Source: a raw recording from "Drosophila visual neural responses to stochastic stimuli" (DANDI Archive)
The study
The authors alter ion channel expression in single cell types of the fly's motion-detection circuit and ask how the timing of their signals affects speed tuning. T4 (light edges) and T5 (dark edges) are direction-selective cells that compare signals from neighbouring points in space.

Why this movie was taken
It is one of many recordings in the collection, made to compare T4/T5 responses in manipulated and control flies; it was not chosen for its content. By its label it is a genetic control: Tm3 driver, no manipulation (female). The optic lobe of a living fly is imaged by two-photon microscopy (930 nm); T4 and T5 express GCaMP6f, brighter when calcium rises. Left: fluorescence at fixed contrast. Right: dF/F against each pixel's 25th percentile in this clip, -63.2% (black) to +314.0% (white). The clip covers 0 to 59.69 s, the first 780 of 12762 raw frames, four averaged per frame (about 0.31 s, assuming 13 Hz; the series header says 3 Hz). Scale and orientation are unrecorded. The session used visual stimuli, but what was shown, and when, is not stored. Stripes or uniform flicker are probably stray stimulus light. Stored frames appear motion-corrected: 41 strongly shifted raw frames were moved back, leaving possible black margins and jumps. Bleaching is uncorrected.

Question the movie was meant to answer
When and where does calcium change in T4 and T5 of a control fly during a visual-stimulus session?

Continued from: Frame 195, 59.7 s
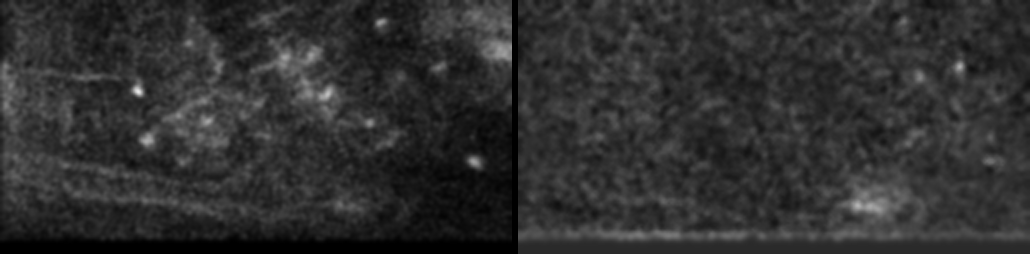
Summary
T4 and T5 neurons compare light-edge or dark-edge signals from neighbouring points in space and depolarise most when an edge moves their preferred way. Calcium then enters their terminals and GCaMP6f brightens. Here two bands of labelled neurites, probably T4/T5 terminals in the lobula plate, were quiet for most of the minute, and four waves of calcium lasting about 2.5 s each crossed them; a fifth was starting as the clip ended.

The waves of 11.7-14.2 s and 23.4-26.2 s ran from the lower tissue border through the lower inner band to that band's upper end. Those of 32.6-35.1 s and 44.9-47.4 s ran the reverse way and crossed the outer band too. At 59.7 s the lower border lit up again, where the first wave began. The background glow, probably stray screen light, rose around the first, third and fifth events (half-way at about 9.8, 33.8 and 58.5 s) and fell around the second and fourth (24.3 and 48.3 s). Light edges, then dark edges, crossing the eye's retinotopic map would explain this. Separate signals appeared in two compact profiles at 28-32 s and in swellings at the top of the inner band at 35.4-36.0 s. The excess present at the start faded together with the edge body, so it need not be calcium. The abrupt shared shifts are probably mostly alignment jumps, because the frame's black border moved with the tissue.

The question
The movie largely answers when and where calcium changed: in waves during the five changes of background light, in an order that reversed for the second pair, with quiet terminals while the light was steady. Two other control flies of the same genotype also had their strongest responses at about 10-12, 34-35 and 59-60 s, and shared the glow changes, which supports visual drive. The exact stimulus is not stored, so light and dark edges are inferred. Likely T4 responses to brightening and T5 responses to darkening are also inferred, since both cells carry GCaMP6f and one plane cannot separate them or assign layers. Small changes of depth may have altered some brightness. One control fly gives no comparison with manipulated flies.

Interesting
1. The order of recruitment reversed between the waves of 11.7 and 23.4 s and those of 32.6 and 44.9 s. Edges probably crossed the retinotopic map in opposite directions; confidence is fairly high, as the order survives realignment. Logged edges of known direction would test it.

2. A pair of profiles beside an isolated spot lit up on both opposite passes, at 13.2 and 33.8 s, in the same place and shape. They may contain terminals of more than one cell, or not be strictly direction-selective. I am fairly sure the structure is the same, but unsure which explanation holds. Labelling single T4 or T5 cells would decide.

3. Waves during brightening involved roughly two to three times more tissue than those during darkening. T4 may be driven harder than T5 here, or the dark edges may be weaker or depth may differ. Confidence is low to moderate. Imaging T4 and T5 separately with edges of matched contrast would test this.

4. Swellings at the top of the inner band fired at 35.7 s with the tissue still, at a site like that active at 32.9 s. Repeated firing of the same neurites is likely, but its trigger is unknown. Repeating the same edge many times would show whether it is locked to the stimulus.

